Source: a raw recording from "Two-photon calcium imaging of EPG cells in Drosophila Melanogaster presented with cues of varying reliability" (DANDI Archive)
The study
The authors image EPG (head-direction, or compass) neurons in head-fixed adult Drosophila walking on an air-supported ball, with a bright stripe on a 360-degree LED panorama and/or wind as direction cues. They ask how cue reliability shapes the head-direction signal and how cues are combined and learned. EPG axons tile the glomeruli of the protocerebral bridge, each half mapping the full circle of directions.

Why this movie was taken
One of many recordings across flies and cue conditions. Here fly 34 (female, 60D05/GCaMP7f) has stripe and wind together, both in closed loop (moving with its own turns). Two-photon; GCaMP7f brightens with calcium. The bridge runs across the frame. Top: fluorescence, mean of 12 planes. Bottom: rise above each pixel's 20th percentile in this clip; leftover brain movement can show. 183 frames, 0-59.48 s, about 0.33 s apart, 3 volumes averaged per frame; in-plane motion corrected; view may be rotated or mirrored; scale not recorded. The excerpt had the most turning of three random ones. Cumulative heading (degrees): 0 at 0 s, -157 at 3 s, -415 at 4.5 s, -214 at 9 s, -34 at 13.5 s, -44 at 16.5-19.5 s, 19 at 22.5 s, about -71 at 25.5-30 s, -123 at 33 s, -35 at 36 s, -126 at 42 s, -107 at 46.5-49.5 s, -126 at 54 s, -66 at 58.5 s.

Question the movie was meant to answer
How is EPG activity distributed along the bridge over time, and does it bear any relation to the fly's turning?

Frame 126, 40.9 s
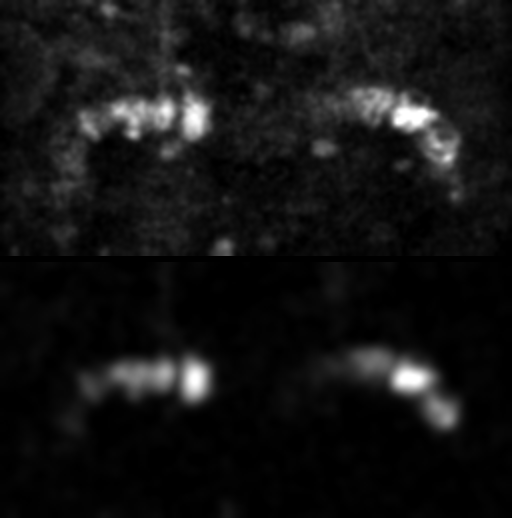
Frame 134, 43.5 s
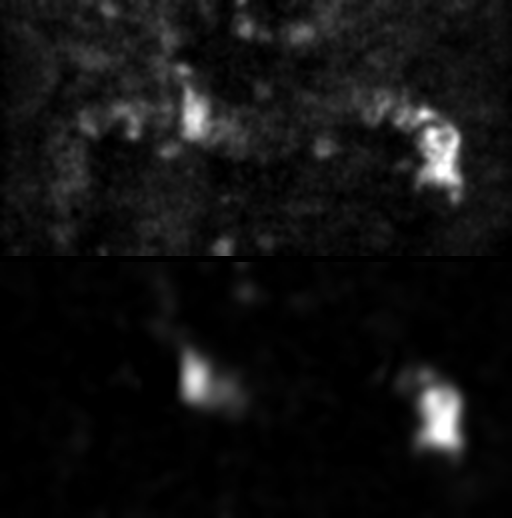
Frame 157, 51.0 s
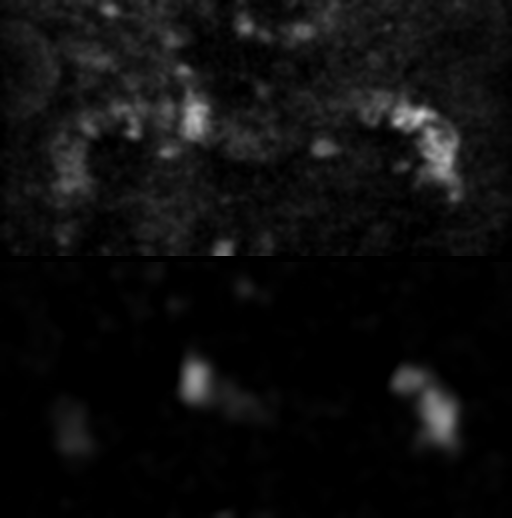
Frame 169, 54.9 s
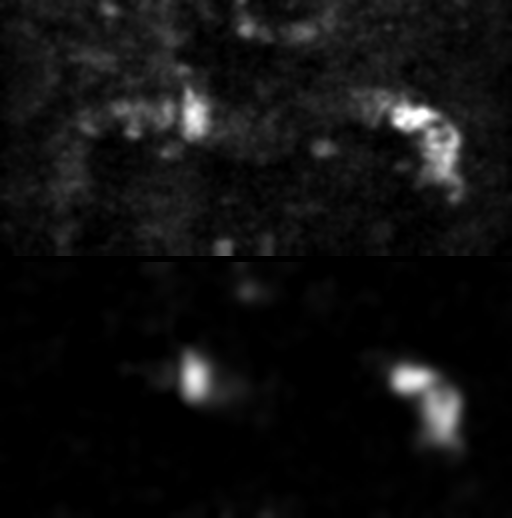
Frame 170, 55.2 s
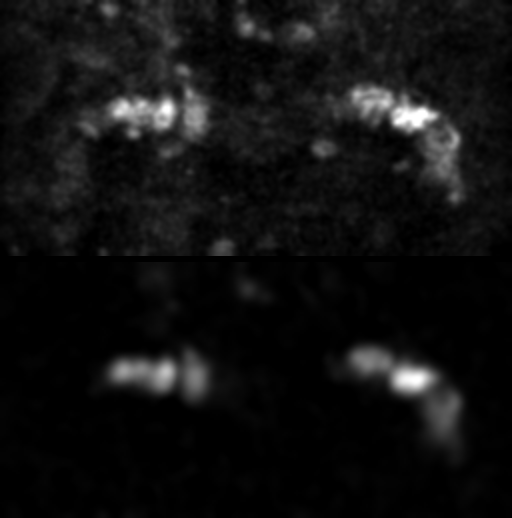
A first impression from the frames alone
The compass leaves a steady heading although stripe and wind are both present, as a broad, weak bump that later recovers. The frames show both EPG copies dimming together, spreading across the map's edge and shifting by about two glomeruli while heading reads -107° three times. They then return to nearly the old place by 52.9 s. At 47.4 s the first half is active at both its outer end and its near-midline glomerulus, so the bump is unusually wide. In established ring-attractor work cues anchor the bump, so a large excursion with two closed-loop cues is unexpected. Inference: low movement drive may have flattened the bump and freed it, or the stripe and wind maps may briefly have pulled toward different directions, giving a blend or two competing bumps. The return to nearly the same place argues against relearning. The dimness is partly due to low signal near the midline, but the second half's outer group is also dimmer than when it was active at 34.0 or 43.5 s.

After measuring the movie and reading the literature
Fly's compass wandered once during a standstill
In one of 17 readable pauses, while a fly appeared to stand still with stripe and wind cues on, its brain's compass signal faded, swung roughly 110 degrees away and came most of the way back within seconds; the cause is untested.

Tests that failed or could not be run come first. The two-bump test was not specific: it also fires in ordinary walking and in all five other movies. Equally dim pauses did not wander, so weakness is not a sufficient cause. Full-rate ball, wind and stripe traces and body video are not available, so complete stillness, a struggling fly and a cue fault are untested. I did not simulate phase error for a dimmed bump.

What is seen: in this clip the EPG activity patch, present in both halves of the bridge, generally follows ball heading (correlation -0.90). At 45-49.5 s four successive heading samples agree within one degree. The patch holds until 46.4 s, fades to under half in one frame, and shifts in steps to a displacement of about 110 degrees (roughly 2.5 glomeruli) at 48.4 s. It is about 35-40 degrees off at 50 s and within 10-17 degrees of its old place at 52.6-53.6 s. Outer-left glomeruli rise from 2% to 46% of their range while the previously bright midline one falls to about 14%. The halves, measured separately, make the same excursion to within 28 degrees.

Brain movement is unlikely: outside landmarks are constant, in-plane shift is a fraction of a pixel, and both halves shift in matching phase. An unseen turn is unlikely because displacement spans two unchanged samples. The 12-plane mean and 0.33-s averaging could blur the first frame, not produce a displacement lasting seconds. A planned cue shift is unlikely, since the 800-s recording matches the paper's stable two-cue block.

The count is small: 1 of 17 readable standing epochs, 1 of 4 in this clip, 0 of 5 other movies. The next largest excursion from the stop position is 55 degrees, and slow. Dimming in pauses is common, though not universal. Outside pauses, offsets as large as -114 degrees occur in fast turning, so only the combination with constant heading is unusual.

Committed reading: a weakened compass in a standing fly slipped once and returned, about 45% likely. Competing maps, attempted turning and undetermined causes share most of the rest.

In the passages read, the source paper says the bump is stable in immobility, excludes immobility from its accuracy measure, and mentions no such event. The nearest opened result is drift of weak EPG bumps and movement-dependent amplitude (PMC5440168); mouse low-gain drift is similar (PMC10060160). What is left as new is a single fast, reversible excursion with two cues present. It deserves a count over the dataset's standing epochs, with full-rate behaviour, before any wider claim.

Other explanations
1. Two competing bumps or map positions, about 15%. At frame 144 a two-place fit (R2 0.91) beats one place (0.65) and a broad plateau (0.80). AGAINST: in most other event frames the gain over a broad bump is 0.01-0.05; the two-place test also fires in ordinary walking (7.8-8.8 s) and in all 5 other movies, so the test failed its specificity check. No cue offset can be assigned because heading is relative to clip start.
2. Attempted turning, grooming or struggling without ball rotation, about 15%. Untestable here.
3. Cue shift or cue fault, about 5%: 7344 volumes at 9.18 Hz = 800 s matches the paper's stable two-cue block, in which Methods describe no shifts; a fault cannot be excluded.
4. Real turn and return between samples, <3%: displacement spans the -107 samples at 48 and 49.5 s.
5. Axial brain movement, <2%: landmarks constant, both halves shift in matching phase. Depth cannot be inspected because only the 12-plane mean is available.
6. Projection, averaging or excerpting: the 12-plane mean could hide a depth change but not light previously dark glomeruli in matching places in both halves. Averaging 3 volumes (0.33 s) can blend a fast move within one frame, so the frame-144 'two-place' look may be partly blur and calcium decay; it cannot produce a displacement lasting from 46.7 to beyond 50 s. The clip was chosen as the most-turning of three random ones, so event frequency cannot be estimated from it. Per-pixel baselines of the lower panel were not used for phase.
7. Slow calcium decay alone: cannot raise outer-left from 0.02 to 0.46.

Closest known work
Nearest opened: PMC5440168 Turner-Evans 2017 (passages opened): E-PG bump amplitude varies with angular velocity; the bump drifts from heading in darkness; weak, variable, often drifting bump when P-EN output is blocked. Same: amplitude tied to movement, weak bump drifts. Differs: darkness or circuit block. LEFT AS NEW: one fast, reversible excursion of about 110 deg in an apparently standing fly with two closed-loop cues.
PMC12321575 (passages opened): same data; says the bump is stable in immobility; no such event reported.
PMC10060160 Ajabi 2023 (passages opened): mouse thalamus, network gain covaries with drift and reset. Same: low gain with shift and return. Differs: mouse, cue shift or darkness.
PMC9729112 Fisher 2022 (passages opened): ExR2 dopamine follows rotational speed and strengthens the cue's influence on EPGs; possible mechanism only.
PMC10881393 Mussells Pires 2024 (passages opened): standing moments excluded from several analyses; nothing on excursions in what was read.
PMC13450861 (not opened): spiking model joining attraction and fluctuation.
Seelig & Jayaraman 2015 (PMC4704792): not in the open collection; from memory it reports bump persistence and drift in standing flies in darkness, an untested lead that could lower the novelty further.

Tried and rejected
Two-place versus one-place fits as a test for competing bumps: positive in the event but also in ordinary walking frames and all 5 other movies, so rejected as evidence. A first residual-shift measure returned only zeros and was discarded; replaced by a masked correlation search with an injected-shift control. Matching the landing place to the other cue's offset: impossible, heading is cumulative from clip start. Fly 44's frame jumps up to 118 deg in a pause: rejected as noise (vector strength 0.05). Dimness as sufficient cause: rejected by equally dim, steady pauses. Searches for fly reports of excursions in immobility found none.

